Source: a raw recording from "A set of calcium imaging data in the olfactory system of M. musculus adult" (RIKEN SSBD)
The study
In vivo two-photon GCaMP imaging at several levels of the olfactory system (sensory neuron cell bodies, their axon terminals in glomeruli, mitral/tufted cells), comparing activity during nasal airflow and during odors.

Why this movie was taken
It is one trial of a series on mechanosensory (airflow) responses; nobody chose it for what it shows. It films olfactory sensory neuron cell bodies in the olfactory epithelium of a living mouse (GCaMP variant not recorded; brighter when calcium rises). Artificial sniffing, one cycle per 0.6 s, is inferred. The site and an unnamed odor are inferred from the folder name 'OE_odor'. Stimulus times are not recorded; odor onset is only estimated, at about 49 s. Both panels show the same 509 x 24 µm strip, 0.66 µm per pixel (enlarged 3x). Top: fluorescence in gray, lightly smoothed. Bottom: dF/F against the mean of 42-47 s, blurred 3 µm: black no change, red +18%, yellow +48%, white +90% or more, blue -15%, cyan -30%. 282 frames, 0.106 s apart, each the mean of 3 scans, cover 30.0 to 59.8 s of a 60 s recording. No motion or bleaching correction; airflow may move the tissue.

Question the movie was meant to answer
Does fluorescence in the cell bodies change during artificial sniffing or the probable odor period, and if so when, and in which cells?

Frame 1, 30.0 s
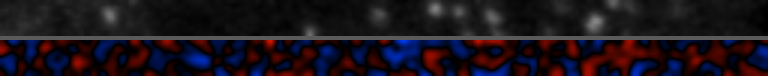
Olfactory sensory neurons are the nose's primary detectors. Each is a bipolar cell that sends a dendrite with cilia into the nasal mucus and an axon to a glomerulus in the bulb. From other work, most express a single receptor type, so any odor should recruit only a scattered subset. Receptor binding raises cAMP through Golf and adenylyl cyclase III. Cyclic-nucleotide-gated channels then admit calcium, a chloride current amplifies the depolarization, and the resulting spikes open calcium channels in the cell body, where GCaMP reports the rise. Some of these neurons also respond to pressure, apparently through the same cascade, so airflow alone might excite them. The experiment asks which cell bodies respond to inferred sniffing and which to the probable odor.

At 30.0 s, well before the estimated odor onset, the neurons show no clear coordinated activity. Roughly eight to ten somata stand out from a dim epithelium, but resting brightness could reflect GCaMP level, depth or basal calcium, so it does not mark them as active. Small increases and decreases relative to the later 42-47 s baseline are intermixed along the strip and do not outline these cells, as expected from photon noise in dim tissue. One frame cannot exclude weak, sniff-locked calcium changes.

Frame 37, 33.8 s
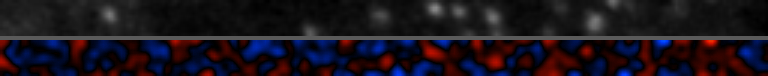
Air is already moving through the nose, and the epithelium follows it. Most visible somata brighten and dim together by about 4-7% either side of their mean every 0.60 s, which is the inferred sniff cycle, and the phase stays steady from cycle to cycle. Dim tissue between cells does so more weakly.

This rhythm is probably mostly tissue movement. A few cells, including a partly visible soma below the central cluster, run in opposite phase. The somata also shift together by 0.1-0.2 µm, and the brightening ends as abruptly as it begins, within about 0.1-0.2 s. Cells carried into or out of focus by airflow would do exactly this. In other work about half of the sensory neurons in the main epithelium are mechanosensitive (PMC4179545), so a small calcium part in the in-phase cells is not excluded.

Otherwise the neurons stay near resting calcium through 33.8 s. One soma in the central cluster sits about 6% above its 42-47 s level while its neighbors do not, but it shows no onset, so it is not a response. If sniffing drives calcium here, it causes no large sustained rise.

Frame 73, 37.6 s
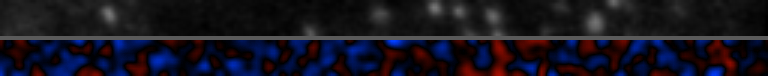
The sensory neurons remain near resting calcium through 37.6 s, while airflow keeps rocking the epithelium at one cycle per 0.60 s. Most somata still brighten and dim in register by about 5-7%, with the same opposite-phase exception below the central cluster. A dip that crosses the brightest soma is therefore not simple noise; it fits the low half of this cycle, when the cell is probably carried slightly out of focus.

The soma in the central cluster stays about 5% above its 42-47 s level when averaged over whole sniffs, and its bright neighbors do not share the excess. A drop in collected light or a general loss of indicator should have affected them all, so higher resting calcium in this cell or a local change in depth is more likely. It neither steps up nor builds, so sniffing is not loading it with calcium.

No soma accumulates calcium over these six or so sniffs. Any calcium response to airflow must be small enough to hide within the movement.

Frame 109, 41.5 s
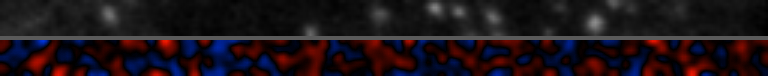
The sensory neurons remain at rest through 41.5 s: no soma begins a sustained calcium rise, and the airflow rhythm continues unchanged, at about 4-8% in the in-phase somata and about 1% averaged over the tissue.

An apparent shared shift, with much of the strip slightly low until about 38.9 s and then slightly high from 39.5 s, comes from glimpsing this fast cycle at slowly slipping phases. Averaged over whole sniffs the tissue stays within about 0.5% of its reference, so there is neither a slow focus change nor a slow recruitment of the epithelium.

The one slow change belongs to a single cell. The soma in the central cluster that had been about 5% high settles to within about 2% of its 42-47 s level, while its neighbors stay level. A small fall in its resting calcium would do this, as would a slight local change in depth. Either way the cell is declining, the opposite of an airflow response that builds up.

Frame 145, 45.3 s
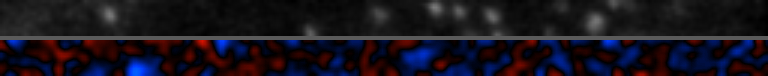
The sensory neurons remain at rest through 45.3 s, and the only clear dynamics are those of the sniff cycle. The brightest soma swings about 8% either side of its mean every 0.60 s, so its slight excess around 42.1-42.7 s and the loss of it by 43.4 s are different points of that cycle rather than firing.

The strip-wide impression of high at 42.1-43.4 s, then mostly low at 44.6 s, has the same origin: averaged over whole sniffs, the tissue departs by less than 1%. The swing keeps the phase and size it had earlier, as a machine-paced airflow should produce, and it still includes oppositely phased cells. Airflow-driven movement through the focal plane therefore explains most of it better than calcium does, though a small sniff-locked calcium signal could lie underneath.

The steadiness matters for what the reference means. The 42-47 s baseline is taken during ongoing sniffing, so it describes neurons under regular airflow and cannot show whether they would be quieter in still air.

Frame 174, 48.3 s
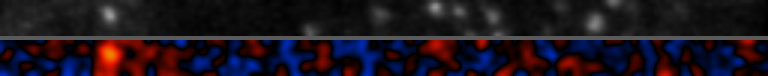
One sensory neuron now begins a calcium rise: the isolated soma far from the central cluster stands roughly 30-40% above its 42-47 s mean at 48.3 s. It was at rest until about 48.1 s, so nearly all of the rise came within about 0.2 s. The increase is centered on the cell body, which brightens without shifting, while the other bright somata stay near baseline or show only a small excess. That favors calcium entry during spiking. A weaker rise in adjacent dim tissue could be scattered light or another cell.

The airflow rhythm runs on up to this moment with the same size and phase as before, and it moves this cell's signal by only about 2%, so neither tissue movement nor the start of sniffing explains a rise this large. In three sister trials the same soma also begins at 48.3 s, which makes chance spontaneous firing very unlikely and points to a timed stimulus.

A selective response is what a matching odor receptor would give, and the estimated onset of about 49 s is loose enough to allow odor arrival now. Without a recorded stimulus time, odor remains the likely cause rather than a shown one.

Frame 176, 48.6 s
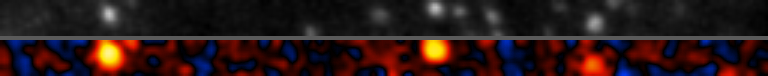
Sensory neurons are now being recruited one after another. In the first cell, calcium keeps climbing, from about 35% above its 42-47 s mean to roughly 70%. The brightest soma of the central cluster follows: its small excess at 48.3 s was hard to tell from flicker, but it reaches about 25% at 48.4 s and 50% at 48.6 s. The first cell's dim, partly visible neighbor starts at nearly the same moment, reaching about 25%. A third bright soma beyond the cluster starts last, at roughly 30% by 48.6 s.

Each increase is centered on a cell body that stays in place, while other somata in the cluster remain near baseline. That argues against motion and for calcium entry during spiking in selected cells.

The order is a property of the cells rather than of chance, because in sister trials the isolated soma again leads at 48.3 s, the cluster cell and the dim neighbor follow within about 0.2 s, and the third soma comes last or ties with the slower of these. The stagger probably reflects differences in receptor affinity, odor access through mucus, or time to spike threshold.

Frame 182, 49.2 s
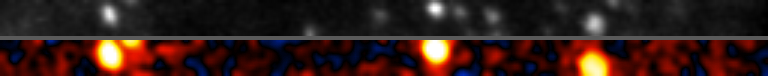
The recruited neurons are now loading calcium strongly, and the third soma is confirmed as a responder. The first cell and the brightest cell of the central cluster both reach about 90% above baseline or more by roughly 49.0 s, where the dF/F scale clips; in raw brightness they go on to about 150% by 49.2 s. The third climbs more slowly, from about 35% to near 50% by 48.8-49.0 s and higher by 49.2 s. The first cell's dim neighbor forms its own peak and keeps rising, wavering between about 30 and 70%.

Neighboring cluster somata stay within their sniff-locked flicker, so the drive is cell-selective, as expected if only some receptors bind the odor. The sustained climb over about one sniff suggests continued spiking, with calcium entry outpacing removal.

The third cell climbs in steps one sniff apart, but this soma already moved most with airflow, so the steps may be movement riding on a smooth rise. The first cell, which moves least, climbs without clear sniff-paced steps. Slow extrusion or indicator kinetics could still smooth over bursts of spikes at each inhalation.

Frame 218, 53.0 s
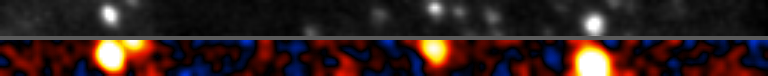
The responding sensory neurons keep calcium high, but their time courses now diverge. In raw brightness, where the dF/F cap does not hide them, the first cell climbs to about 225% above baseline near 51.7 s and the third, the slowest starter, to about 180% near 52.2 s; both then level off and only just begin to ease. The dim neighbor of the first cell peaks near 51.5 s at about 185% and falls sooner, a course of its own that scattered light from the first cell would not give. The brightest cluster cell peaks first, near 49.4 s at about 135%, and sags to about 100% by 53.0 s.

With one cell falling while others rise, a shared change in focus or collected light cannot explain them. The sag probably reflects falling spike output while the stimulus continues: calcium-calmodulin feedback on the transduction channels, or depolarization inactivating sodium channels, both described in these neurons (PMC7198493). Fading odor at that cell is also possible.

One more dim cell, partly visible beside the third, gains about 20% from roughly 49.5 s and does so in sister trials too, so it is probably a weak responder. Recruitment stays sparse, as receptor selectivity predicts. The airflow swing of the unresponsive somata continues at its earlier size and phase, so airflow itself did not change.

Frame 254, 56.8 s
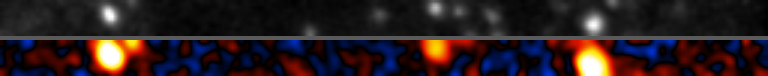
All the clearly responding sensory neurons are now losing calcium, at different rates. In raw brightness, between 53.0 and 56.8 s, the brightest cluster cell falls from about 100% to 70% above baseline and the dim neighbor of the first cell from about 155% to 95%. The first cell falls only from about 215% to 190%, and the third from about 175% to 140%. The first and third thus remain beyond the 90% cap while clearly declining, so in none of the four does calcium entry still keep pace with extrusion.

Non-responding somata stay in place near baseline, which argues against bleaching or a focus shift as the main cause. Cell-specific adaptation fits the unequal decay. A slowly falling odor concentration would also fit if weakly driven receptors drop out first, and without an offset time the two cannot be separated.

A dim soma on the cluster side of the third cell probably joins late: it brightens from about 55.6 s and is roughly 20% up by 56.8 s. The same cell does not do this in three sister trials, so spontaneous firing or a late, variable response is more likely than reliable odor drive.

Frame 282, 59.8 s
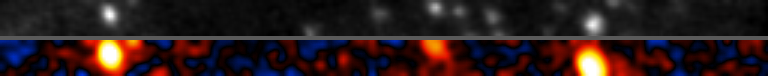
The responding sensory neurons keep losing calcium, but none of the four clear ones returns to baseline before the movie ends. In raw brightness, averaged over the last sniff or so, the first cell is still about 160% above its 42-47 s mean, the third about 120%, the first cell's dim neighbor about 80% and the brightest cluster cell about 50%. The cluster cell shows no sudden late drop; its value wavers with the sniff cycle around a smooth decline. The late-rising dim soma near the third cell stays about 20% up, whereas a faint excess at another cluster soma at 58.3 s does not persist.

The decay has two speeds, with time constants near 10 s in the cluster cell and the dim neighbor and 17-20 s in the first and third cells. Indicators of the GCaMP6 family have half-decays well under a second in other preparations (PMC4846379), so indicator kinetics alone probably do not set this pace. Waning spiking, slow extrusion and fading odor remain inseparable without a known offset.

Over the whole movie four cells respond clearly from about 48.3 s, with one weak cell beside the third and one late cell less certain. This sparse pattern, repeated in sister trials while the airflow rhythm stays the same, fits receptor-selective odor activation. Before then sniffing produced only a fast 0.6 s swing, probably mostly tissue movement, and no sustained rise.

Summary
Olfactory sensory neurons turn receptor binding into cAMP, open cyclic-nucleotide-gated channels, depolarize and spike; calcium entering the soma then brightens GCaMP. From other work, each cell expresses mostly one receptor, so an odor should recruit few cells.

From 30.0 to about 48.1 s the neurons stayed near resting calcium while airflow rocked the tissue: most somata brightened and dimmed by about 4-8% every 0.60 s, a few in opposite phase. An isolated soma rose first, at about 48.3 s. The brightest cell of the central cluster and a dim neighbor of the first cell followed at about 48.4 s, and a third soma beyond the cluster at about 48.6 s. The cluster cell peaked near 49.4 s at about 135% and ended near 50%. The dim neighbor peaked near 51.5 s, the first cell near 51.7 s (about 225%) and the third near 52.2 s (about 180%); all then declined, the first and third most slowly, to about 160% and 120%. A dim cell beside the third probably gained about 20% from 49.5 s, and another dim soma rose by about 20% only from 55.6 s. Most likely spiking persisted and then waned unequally as extrusion continued.

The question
For the probable odor period, yes: calcium rises in four cell bodies, starting at 48.3-48.6 s and lasting to the end, with a fifth, weak cell probable. Other visible somata stay near baseline, apart from one late dim cell, so neither motion nor a focus change explains it. The same four cells respond in the same window in three sister trials, which rules against chance firing, and the airflow rhythm does not change at onset, which argues against an airflow response. With stimulus times unrecorded, odor is still an inference.

For sniffing, fluorescence does change, at the sniff rhythm, in most somata and weakly in dim tissue. Opposite phases in different cells, a shared shift of 0.1-0.2 µm and abrupt rises and falls point mainly to tissue movement. A small sniff-locked calcium signal, or a steady elevation throughout, is not excluded because no airflow-free period is identified.

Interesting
1. The cluster cell sags from about 49.4 s while the third cell climbs until about 52 s. Receptor-specific adaptation, or spike failure under strong drive, could explain this. The divergence is clear, its cause is not. Repeated pulses at several concentrations, with measured odor delivery, would help separate adaptation from fading odor.

2. The first cell and its dim neighbor both respond, but the neighbor falls about twice as fast, so they are separate cells rather than scattered light. They probably carry different receptors for the same odor, though the same receptor with different calcium handling is possible. An odor panel, then receptor labeling of the same cells, would test this.

3. The 0.6 s swing could hide real airflow sensitivity. I think it is mostly movement, with moderate confidence. A calcium-independent reference fluorophore in the same cells, or imaging with airflow paused, would separate the two.

